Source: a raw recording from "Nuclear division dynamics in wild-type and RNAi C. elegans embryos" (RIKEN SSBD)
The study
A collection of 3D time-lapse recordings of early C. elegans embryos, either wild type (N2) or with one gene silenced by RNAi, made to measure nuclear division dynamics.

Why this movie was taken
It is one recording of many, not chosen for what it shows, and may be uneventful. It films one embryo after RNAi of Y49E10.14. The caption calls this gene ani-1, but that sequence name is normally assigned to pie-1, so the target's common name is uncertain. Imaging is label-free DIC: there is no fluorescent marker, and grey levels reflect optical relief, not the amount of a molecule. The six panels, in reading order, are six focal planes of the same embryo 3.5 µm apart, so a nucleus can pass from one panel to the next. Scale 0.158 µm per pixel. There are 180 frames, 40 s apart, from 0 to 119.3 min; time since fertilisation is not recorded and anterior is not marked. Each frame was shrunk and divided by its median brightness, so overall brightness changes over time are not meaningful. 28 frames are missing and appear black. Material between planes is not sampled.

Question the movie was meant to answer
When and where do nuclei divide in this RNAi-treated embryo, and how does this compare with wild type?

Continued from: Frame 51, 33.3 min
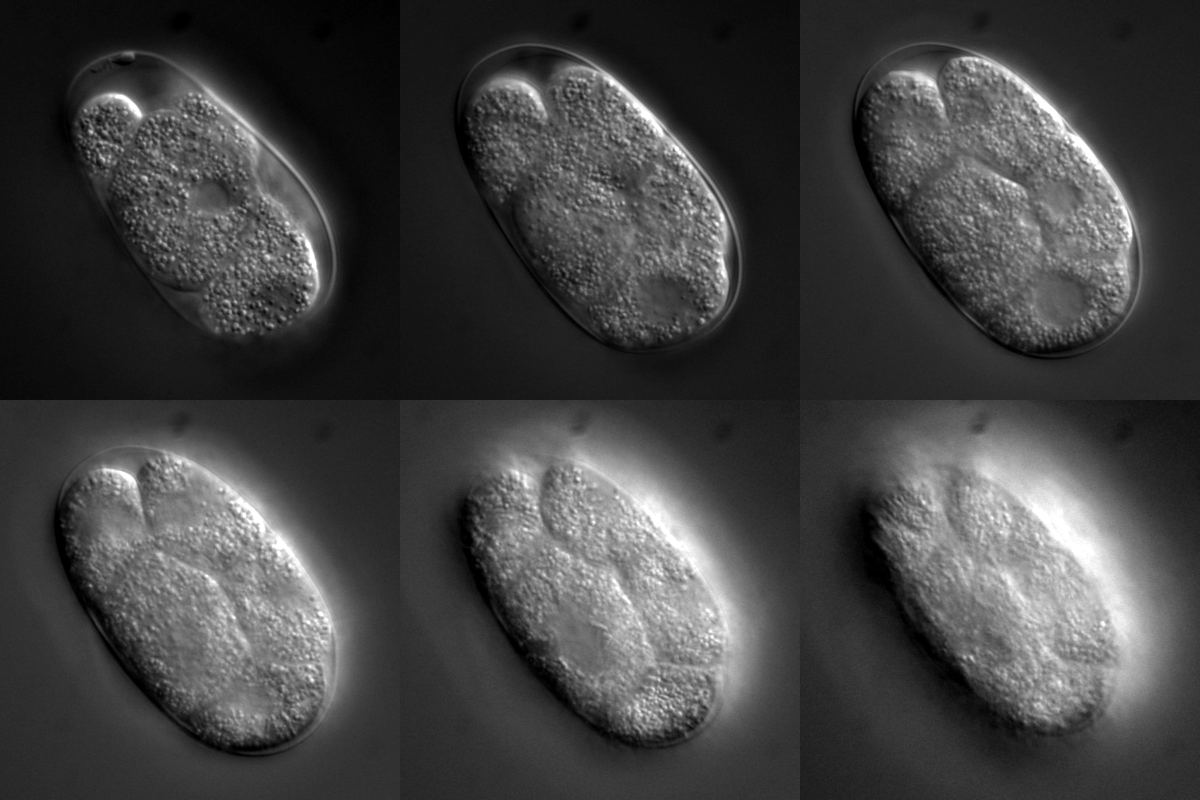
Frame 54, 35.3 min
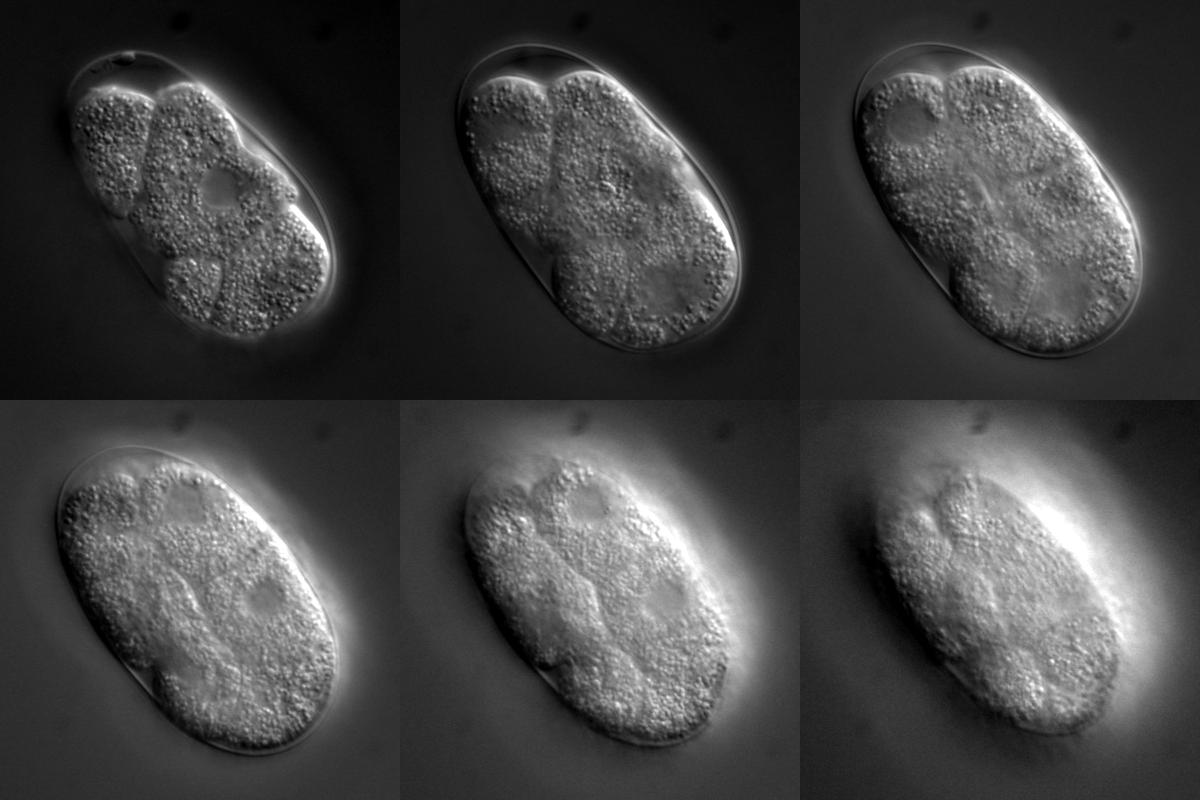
EMS has gone through anaphase and is cleaving into presumptive MS and E, about three minutes after the AB pair. At 34.0 min it is one elongated cell with a diffuse clear zone. By 34.7 min it has stretched along the ventral side, and by 35.3 min a deep ventral notch cuts off a rounded posterior lobe against P2, probably E. This implies a spindle near the anterior-posterior axis, which in wild type depends on Wnt/Src signalling from P2. MS and E fates cannot be read here, and cytokinesis may be incomplete.

Four AB daughter nuclei are now distinct, supporting the earlier ABp assignment. Each pair is split between shallower and deeper planes. The deeper ABp nucleus shifts from the third plane to the fourth and fifth, probably through left-right skewing plus residual embryo rotation. ABa's cleft flattens as its daughters adhere.

P2 stays undivided, but its clear zone is less sharply bounded, perhaps nearing envelope breakdown. No division defect appears.

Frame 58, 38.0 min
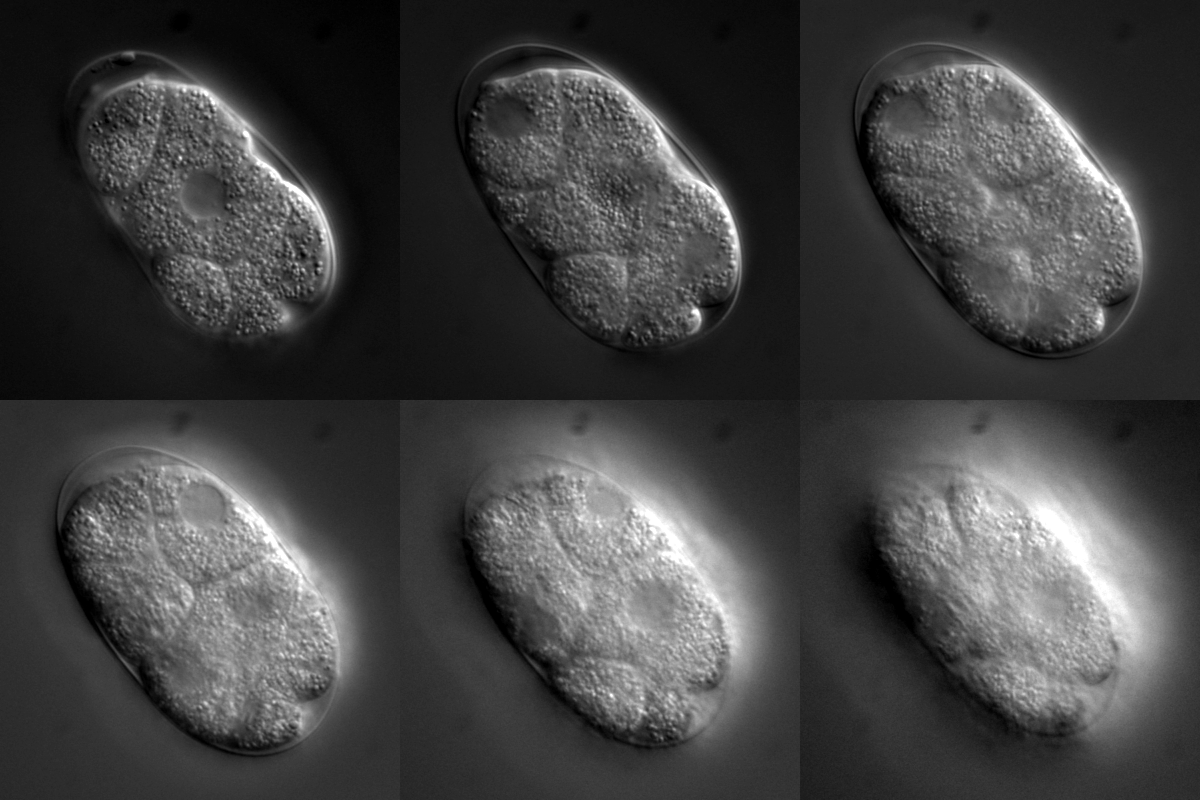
P2, the germline precursor, now divides last, taking the embryo toward eight cells. Its bounded nucleus has given way to a diffuse clear zone that elongates by 36.7-37.3 min, fitting anaphase spindle elongation. At 38.0 min a sharp notch opens at the posterior surface through several planes, about three minutes after EMS furrowed. The smaller lobe lies against E and is presumably P3; the larger dorsal lobe would be C. In wild type, P2's polarity reverses so that P3 is born next to E, and this geometry agrees, though cleavage is incomplete.

EMS has apparently finished cytokinesis: E is enclosed by a continuous curved border by 36.0-36.7 min. Clear zones in E and, in a deeper plane, probably MS suggest nuclei are re-forming.

The four AB daughters are in interphase, with growing nuclei, and ABa's anterior cleft has smoothed as contacts spread. Division order remains wild-type-like; PIE-1 loss would mainly alter later fates, so this does not exclude it.

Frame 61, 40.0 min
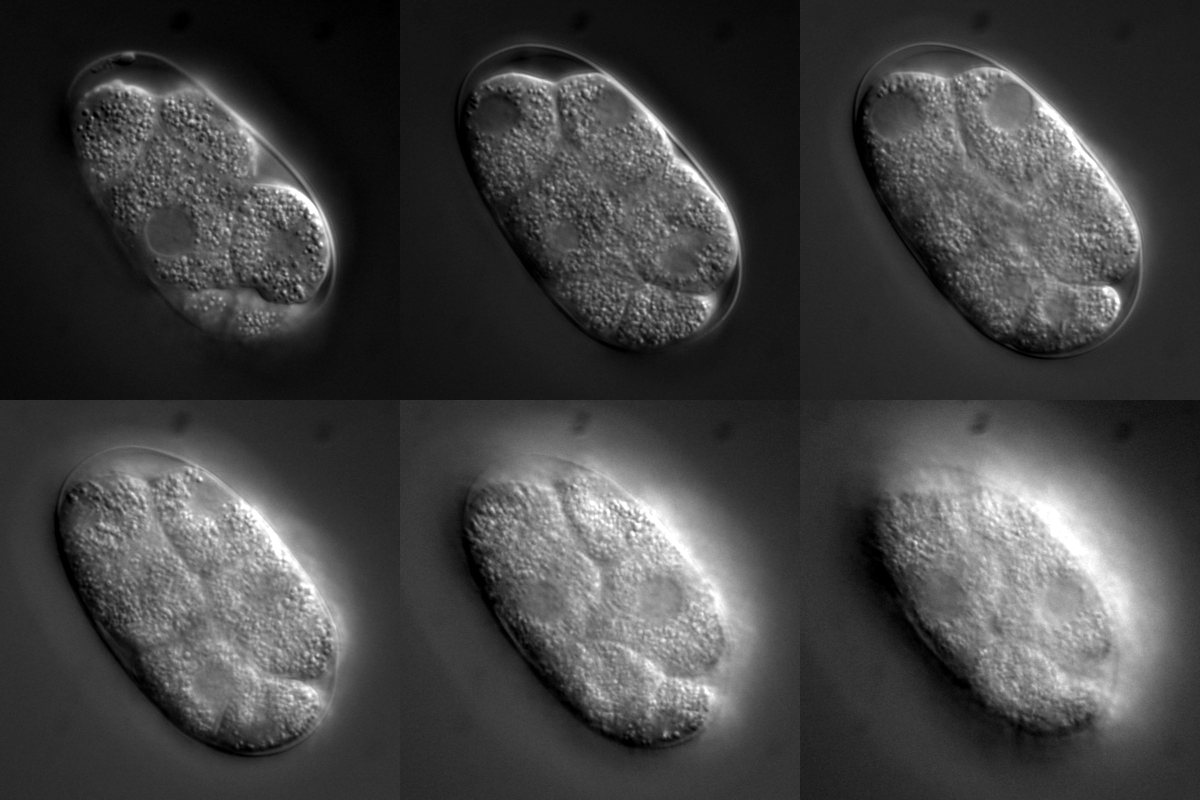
P2 has cleaved into presumptive C and P3, giving an eight-cell embryo. The posterior notch of 38.0 min is now a boundary through several planes. C is a rounded dorsal cell with a clear nucleus, and the smaller P3 fills the posterior end with its own compact clear zone beside E. Both nuclei have probably re-formed within about two minutes of furrowing. The unequal sizes and P3-E contact support the earlier identification and suggest that germline asymmetric division still works.

The embryo also rolls about its long axis, mostly after 38.7 min. C and the dorsal ABa daughter rise to shallower planes, E sinks, and the shallow ABp daughter's nucleus moves ventrally. This coordinated shift points to whole-embryo rotation, perhaps driven by reshaping cells inside the shell, rather than separate nuclear migrations. It probably also brings the ABa daughters' anterior notch back into view.

The AB daughters and presumptive MS have distinct interphase nuclei. No new mitosis or nuclear defect is evident.

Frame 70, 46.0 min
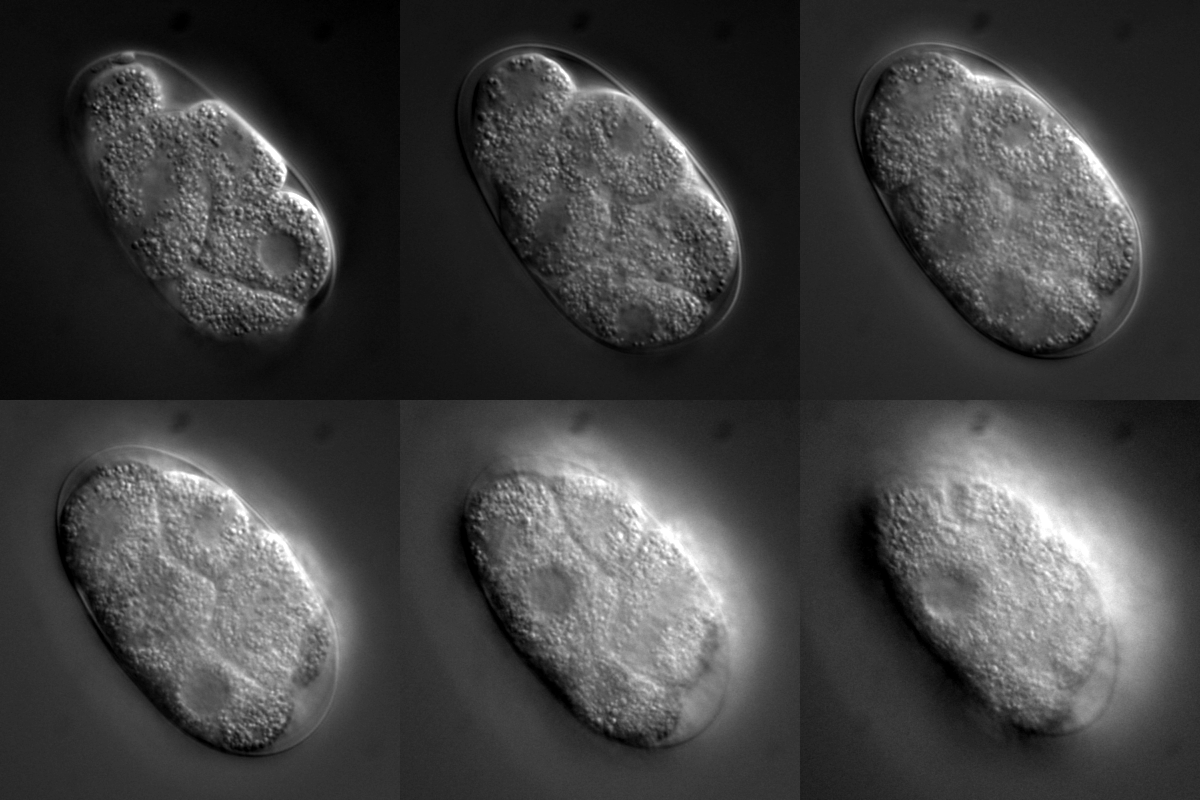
The four AB granddaughters are in mitosis together, ahead of the EMS and P2 descendants, so the AB lead persists into this round. Their nuclei enlarge and stay well outlined to about 42.7 min. They blur over 44.0-44.7 min, and by 46.0 min all four are diffuse or irregular clear zones in cells that are changing shape, fitting envelope breakdown followed by spindle elongation, with some cells probably already in anaphase. MS, E, C and P3 keep recognisable nuclei, including P3's compact one.

No completed AB cleavage is visible. ABa's daughters furrowed apart from 32.0 min, about 15 min after AB's furrow at 17.3 min, so another division soon would fit a similar cycle length.

The AB cells also bulge: clefts between ABa's daughters and beside C deepen, and one ABa daughter pushes anteriorly as a necked lobe. Rising cortical tension during mitotic rounding probably contributes, perhaps with spindle elongation. Fluid space opens posteriorly in the deeper planes as the deep ABp daughter reshapes beside its E and P3 neighbours. No nuclear defect is evident.

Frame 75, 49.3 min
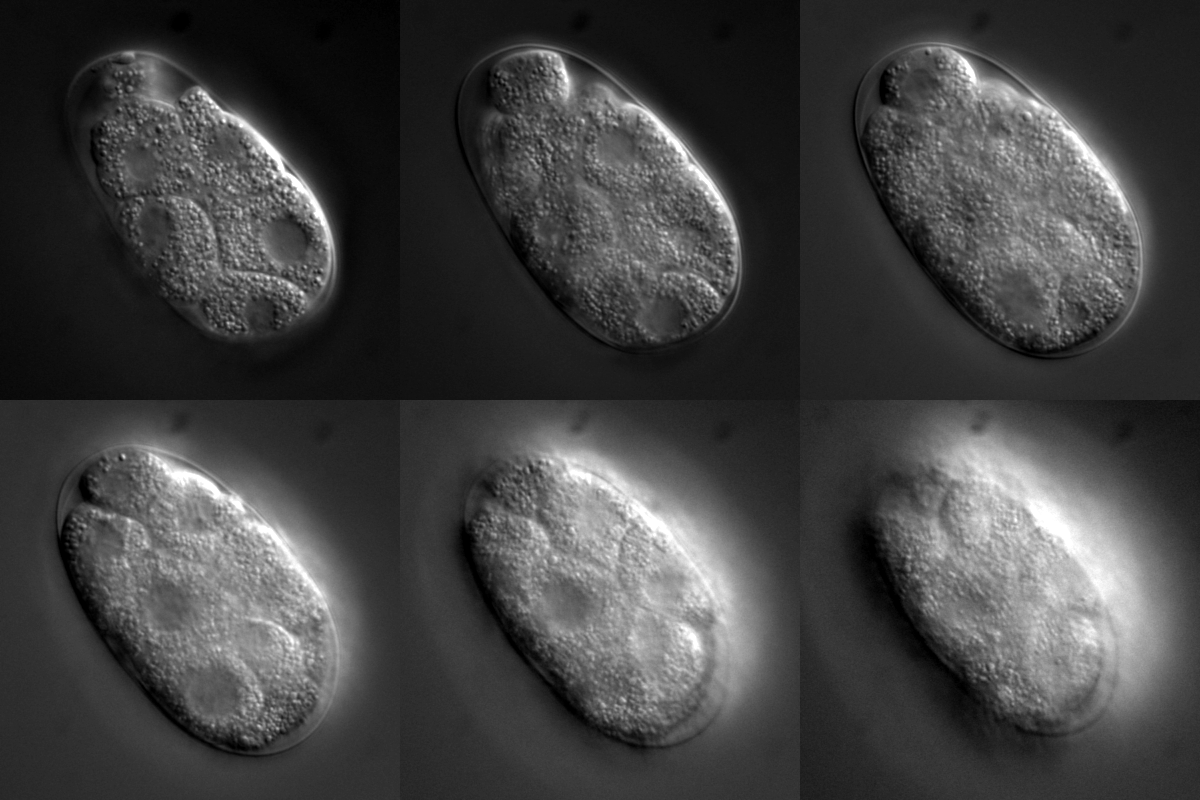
The AB lineage is completing its third round of division, taking the embryo toward twelve cells: eight AB great-granddaughters plus MS, E, C and P3. The deeper ABp daughter shows this best. Its long clear zone gives way at 46.7 min to a notch at the posterior surface, and by 47.3 min a rounded posterior lobe is distinct from an anterior sister with its own granule-free patch.

New borders and clear zones also appear among the other AB descendants, including a nearly pinched-off cell at the anterior pole, though some cleavages may be unfinished. Near-synchronous division about 15 min after ABa's last furrow suggests that the AB cells still share similar cycle timing.

MS, E, C and P3 keep bounded nuclei, so none is visibly in mitosis. Sister nuclei are sharpening by 49.3 min, consistent with envelope re-formation. The posterior fluid gap narrows as the new ABp lobe rounds up into it. No nuclear defect is evident.

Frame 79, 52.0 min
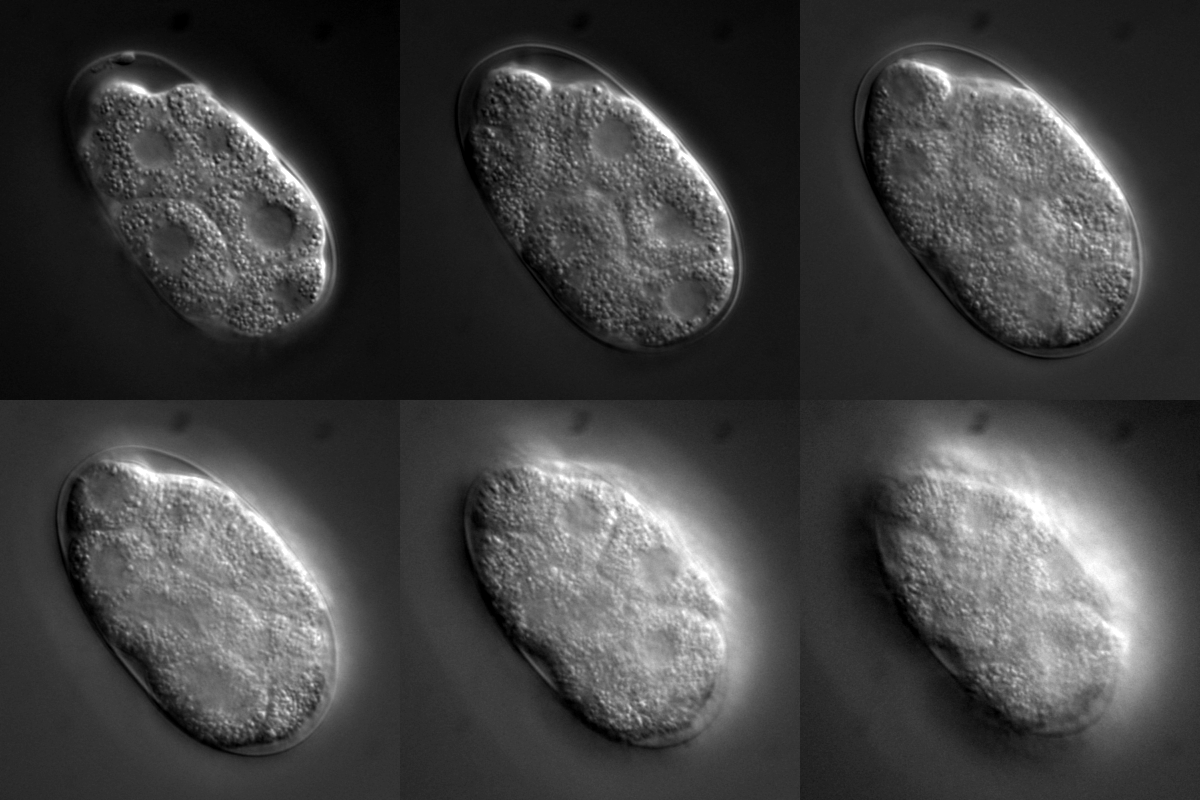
MS and E, the EMS daughters, are entering mitosis while the new AB cells return to interphase, so the AB-before-EMS order carries into this round. Both nuclei are large and bounded at 49.3 min. MS's outline fades during 50.7-51.3 min, and by 52.0 min both cells hold only broad, diffuse clear zones, fitting near-synchronous envelope breakdown and spindle assembly. No furrow is definite, though anaphase may already have begun. EMS furrowed at about 35 min, so this cycle is slightly longer than that of the AB cells.

C and presumptive P3 keep bounded nuclei and lag behind, as in wild type.

The AB nuclei round up and enlarge, consistent with envelope re-formation and nuclear import. These cells also relax: the anterior lobe sinks back among its neighbours, opening fluid space beneath the shell, while the rounded posterior ABp descendant spreads, probably as cortical tension falls and adhesion resumes. No nuclear defect is evident.

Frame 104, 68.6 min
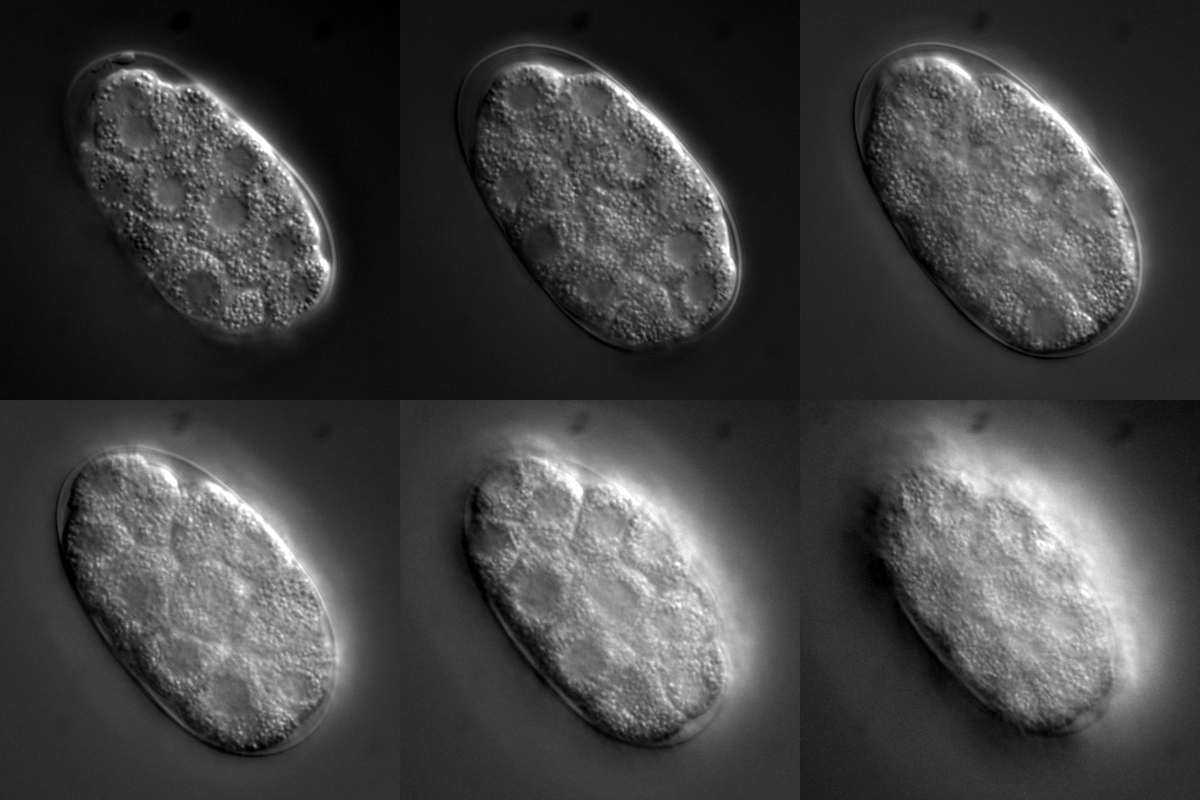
The embryo has passed through the later divisions of this round and the AB cells' next one, and should now hold about 24 cells. By 54.7 min rounded, separate cells replace the broad MS and E clear zones, fitting completed division. C follows: its nucleus blurs at 54.7-55.3 min, stretches into a long clear band by 56.7 min and is split by a dorsal furrow at about 57.3-58.0 min.

The germline cell P3, still with a large bounded nucleus at 57.3 min, goes next. Its outline blurs by 58.7 min, its clear zone lengthens, and a posterior furrow cuts it at 60.0 min. By 61-63 min two cells have their own clear zones: one beside C's posterior daughter, presumably D, and a granule-rich one beside E, presumably P4. P3 thus divides about 3 min after C, and last before the AB wave, the order expected in wild type.

The AB cells keep large, bounded nuclei until about 61 min. These are largely lost by 63.3 min as deep anterior clefts form, and more numerous, smaller nuclei emerge by 66.0-68.6 min. About 16 min separates this AB round from the last, only slightly longer than before. Nuclear size probably falls with cell volume.

Most cells are back in interphase and have flattened together. E ingression remains unresolved; no nuclear defect is evident.

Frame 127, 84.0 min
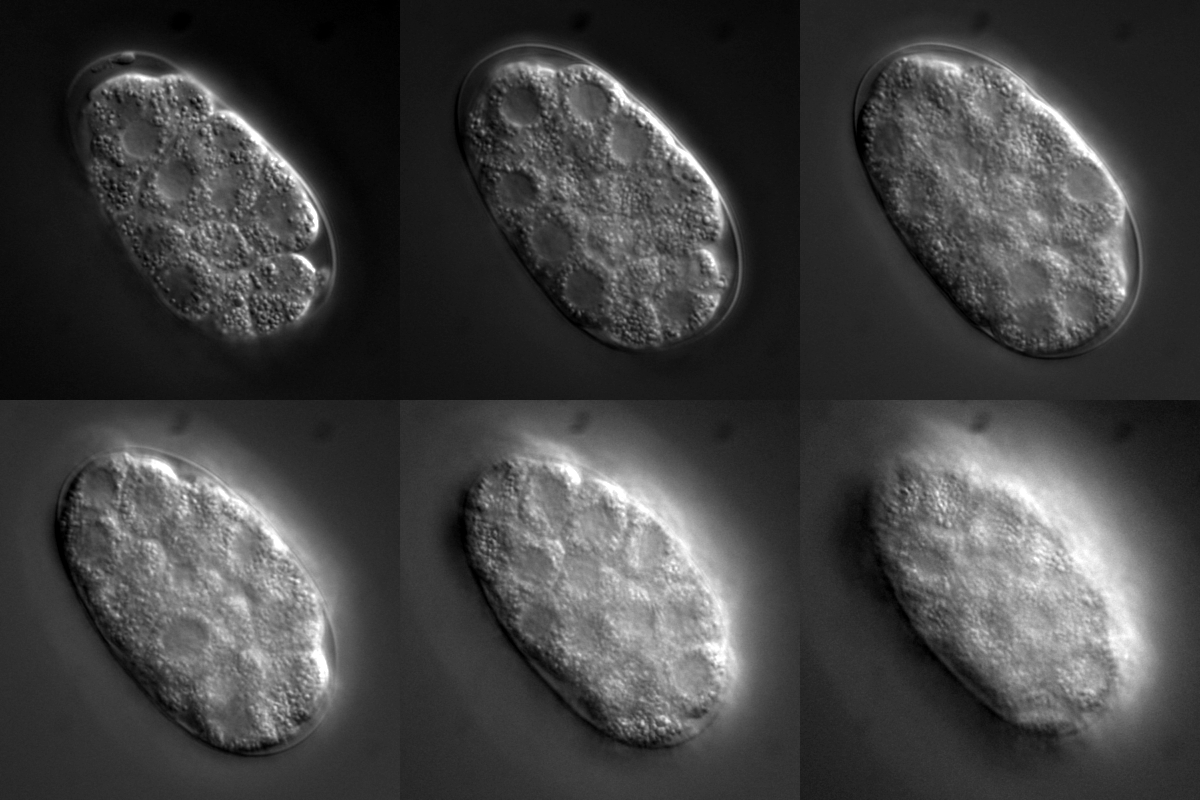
The embryo is dividing lineage by lineage: a deep group, probably the MS daughters, goes first, then two dorsal cells, probably both C daughters, while many AB cells remain between divisions. In the fifth plane, large mid-embryo nuclei blur by 71.3-74.0 min, and new borders and smaller clear zones appear by 76.0-78.6 min. That is about 20 min after MS divided, close to the wild-type order, although residual rolling makes this assignment tentative.

The two dorsal cells carry large clear nuclei, side by side, until about 82.0 min, and both nuclei are gone by 84.0 min, so the sisters divide almost together. The more posterior one shows it best: a broad, elongated clear zone at 81.3-82.7 min, then two rounded lobes parted by a deep notch at 84.0 min, fitting anaphase followed by furrowing. C furrowed at about 57-58 min, so this cycle is longer, about 26 min.

The anterior AB nuclei are now large and sharply bounded, probably late interphase or prophase. With roughly 20 min since their last round, the AB cycle is lengthening, as in wild type. E ingression remains unresolved, and no nuclear defect is evident.

